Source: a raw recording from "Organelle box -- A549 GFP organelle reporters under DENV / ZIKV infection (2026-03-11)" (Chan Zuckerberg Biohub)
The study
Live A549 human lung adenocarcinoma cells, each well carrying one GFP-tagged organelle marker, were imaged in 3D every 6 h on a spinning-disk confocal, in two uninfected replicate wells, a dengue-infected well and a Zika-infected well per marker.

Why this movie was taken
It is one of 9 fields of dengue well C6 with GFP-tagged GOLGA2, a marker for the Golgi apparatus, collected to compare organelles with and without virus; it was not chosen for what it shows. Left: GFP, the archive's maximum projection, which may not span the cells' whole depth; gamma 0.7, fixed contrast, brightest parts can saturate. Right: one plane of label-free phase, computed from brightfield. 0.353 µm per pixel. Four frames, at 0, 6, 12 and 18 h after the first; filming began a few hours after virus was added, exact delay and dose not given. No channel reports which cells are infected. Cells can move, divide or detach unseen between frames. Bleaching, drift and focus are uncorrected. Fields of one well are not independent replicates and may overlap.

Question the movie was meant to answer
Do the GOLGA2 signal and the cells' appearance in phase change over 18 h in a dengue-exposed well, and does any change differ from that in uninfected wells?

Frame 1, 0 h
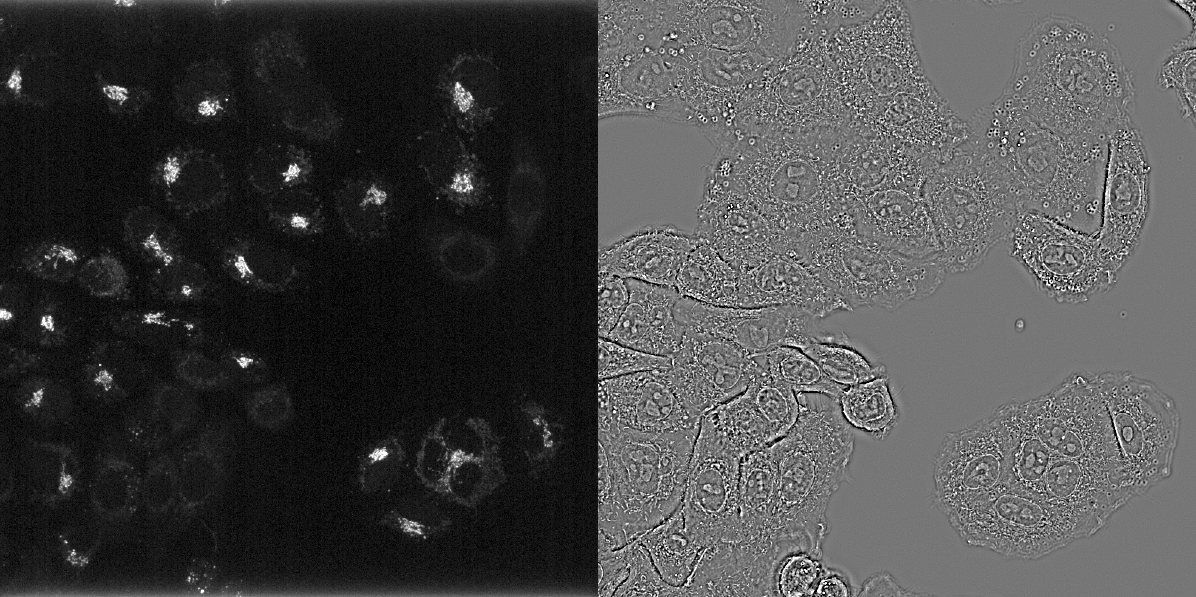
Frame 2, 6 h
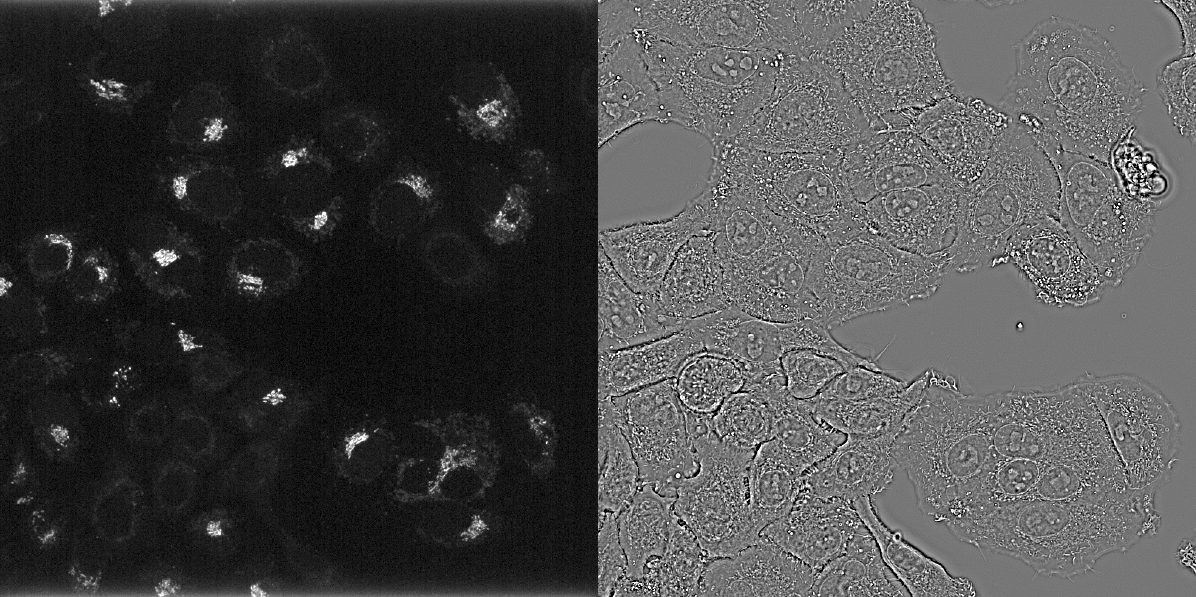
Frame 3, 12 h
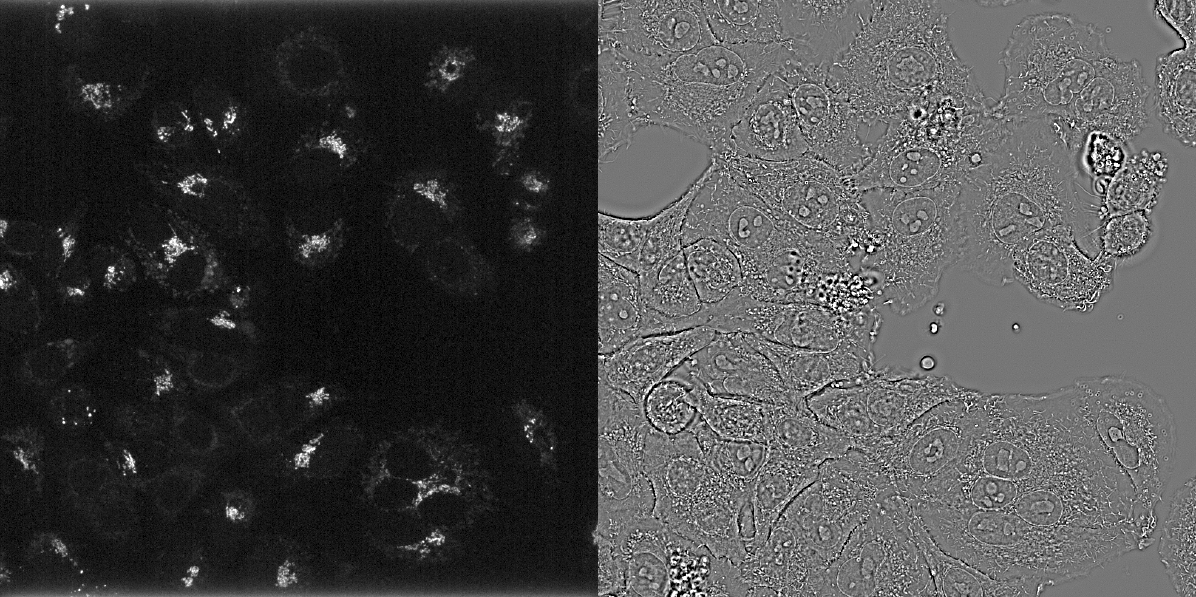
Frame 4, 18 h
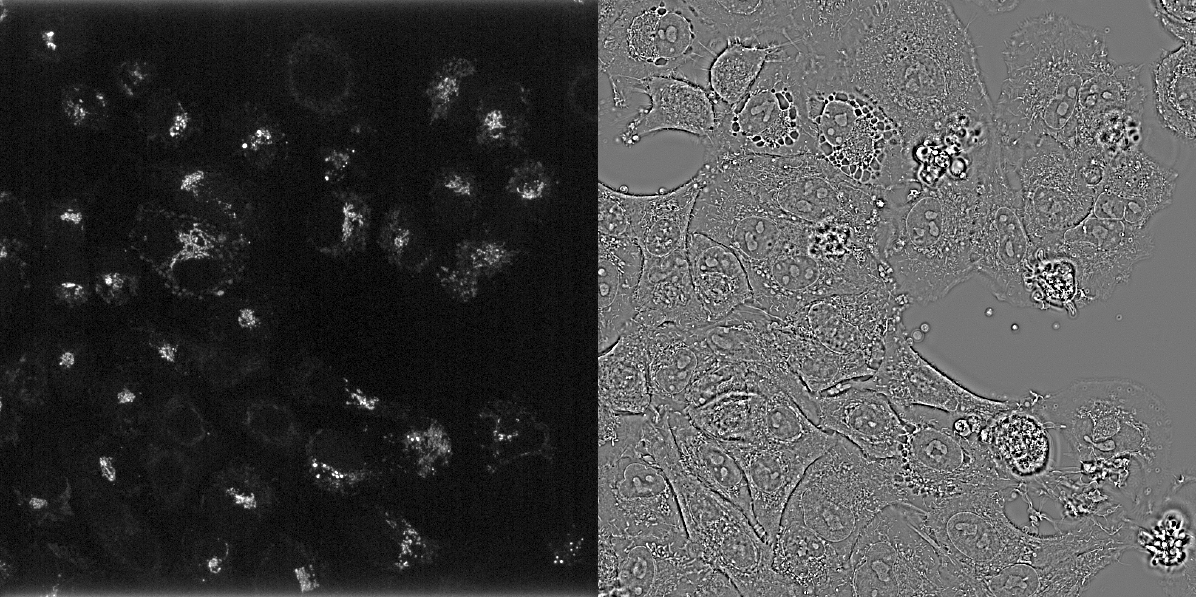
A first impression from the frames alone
Possible sister cells both form rings of vacuoles, but their Golgi differ. In the frames, two close-set nuclei with short, rod-like GOLGA2 pieces at 12 h are followed at 18 h by two adjacent cells whose nuclei are each ringed by large, GOLGA2-negative vacuoles. One keeps a gathered Golgi. In the other, GOLGA2 forms rounded, very bright globules, one of them detached from the rest. It is inferred that these are daughters of one division. If so, a state inherited from the mother (infection, ER load or damage) may set vacuolation in both, while Golgi rounding is a later or separate step. Matched vacuoles with unmatched Golgi would separate two processes that bulk comparisons merge. Spread between neighbours, or shared local conditions, would look the same.

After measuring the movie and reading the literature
Vacuolated sister cells share rounded Golgi, not contrasting ones
In one dengue-exposed well, two cells that probably came from one division both filled with large vacuoles by 18 h, and both had rounded Golgi pieces, as did 6 of the 7 vacuolated cells counted, so the proposed mismatch between vacuoles and Golgi is only a difference of degree.

What could not be tested comes first. No channel shows infection, nothing marks the vacuoles, division was not filmed, and there is one sister pair. Inheritance of a vacuolating state is therefore untested. The proposed separation of vacuolation from Golgi rounding could be tested, and came out against the first reader.

The cells themselves are as described. One cell with a compact Golgi at 6 h is replaced by two close-set nuclei with four short Golgi pieces at 12 h, as is usual after mitosis, and by two ring-vacuolated cells at 18 h; field shift is small. Neither mother nor 12-h daughters show rings, so the vacuoles formed after division. Rings occur in 4 cells of this field, 2 in DENV_4 and 1, mild, in DENV_2, and in none of two uninfected fields and one Zika field. All dengue fields are one well, so this is an association with that well.

The right cell has a detached globule and a more broken Golgi (7 pieces against 2), but the left Golgi is also globular: 0.47 against 0.63, with a median of 0.31 in other cells. Over all vacuolated cells 6 of 7 exceed 0.45, against 4 of 71 other Golgi objects. Ranked within fields, p = 5e-5, and this survives clipping, brightness normalisation and other filter sizes. Saturation alone therefore does not produce it. The projection could still overlay or omit pieces and so contribute to the left-right difference; it does not affect the vacuoles, seen in a single phase plane.

Against this reading: one clearly vacuolated cell scores 0.34 and fell from 0.45; globules also occur in a few unvacuolated cells, including one uninfected cell with a lone bright spot and rounded cells; field-wide globule counts do not separate dengue from Zika; cells were chosen unblinded and are not independent. Before rings, at 12 h, scores were 0.25 to 0.47, and 6 of 7 rose by 18 h, giving no clear order.

Whether the sisters match by inheritance or chance is open: some pair this close arises in 30% of random draws, and two unringed cells lie near them, though rounded.

The nearest known result is shared vacuoles and matched death in A549 sisters under a toxin (PMC6039982). Flavivirus vacuolation (PMC7508361) and GM130 change under dengue (PMC8648732) are known. What is left is the association of ring vacuoles with globular GOLGA2 in living cells, worth a blinded count in all nine dengue fields and further wells.

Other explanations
For why both sisters vacuolated:
1. State inherited from the mother, about 45%. For: both sisters concordant. Against: no rings in mother or 12-h daughters; one pair only.
2. Coincidence, about 30%. For: four vacuolated cells in this field, and 30% of random draws give some pair this close. Against: that test counts any near pair; a pair named in advance would both be hit in about 1.3% of draws (4/31 x 3/30, arithmetic), but this pair was picked after it was seen.
3. Local conditions or spread, about 20%. For: a third vacuolated cell at (62,35). Against: two cells lying between, apparently another sister pair, show no ring; they are rounded, which could hide vacuoles.
4. Recent division causes vacuoles, about 5%. Against: the vacuolated cell at (345,460) kept one nucleus at 6, 12 and 18 h.
For the Golgi difference: separate or later Golgi step in one sister, about 15%; difference of degree within one state, about 70%; slow post-mitotic reassembly or projection geometry, about 15%. Rounded or dividing cells also give globules (DENV_4 and Zika examples), so globules are not specific to vacuolation.

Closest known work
Nearest: PMC6039982 (opened), live tracking of A549 cells given yessotoxin. Same: A549 sisters share vacuoles and tend to die alike (23 of 25 pairs concordant at 200 nM). Differs: toxin not virus, vacuoles already in the mother, no Golgi marker.
PMC7508361 (passages opened): Zika in human myoblasts, paraptosis-like vacuolation; cites Monel 2017 (not opened) for massive vacuolation. Differs: Zika, other cells, no sisters, no live Golgi.
PMC8648732 (passages opened): dengue and Zika change GM-130 (GOLGA2) staining to expanded or fuzzy and dispersed. Differs: fixed BHK, Vero and mosquito cells, no globules, vacuoles or sisters in the passages seen.
PMC7160038 (passages opened): overexpressed GM130 forms round droplets; no virus. A possible basis for globules with a tagged reporter.
PMC9640912 (passages opened): live dengue and ER reporter in U2OS; passages seen report no sister comparison.
PMC2045667 (not opened, abstract): dengue triggers the unfolded protein response in A549.
Left as new: in living dengue-exposed A549 cells, ring vacuolation goes with globular GOLGA2 in 6 of 7 cells, and one probable sister pair vacuolated after, not before, division.

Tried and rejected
Automatic dark-disc counting picked up debris and missed rings, so vacuolated cells were picked by eye, unblinded. Phase cross-correlation drift gave shifts up to 199 px and was replaced. Field-wide globule counts do not separate conditions (18 h: DENV 20, 15, 9; uninfected 7, 5; Zika 16), so no dengue-specific Golgi change is claimed. Uncoupling of vacuoles from Golgi rounding was tested and not supported. The 0.45 cut was chosen after looking; other cuts were then run. Needed but not possible: sister-versus-neighbour concordance over many pairs, infection status, vacuole identity, more wells.

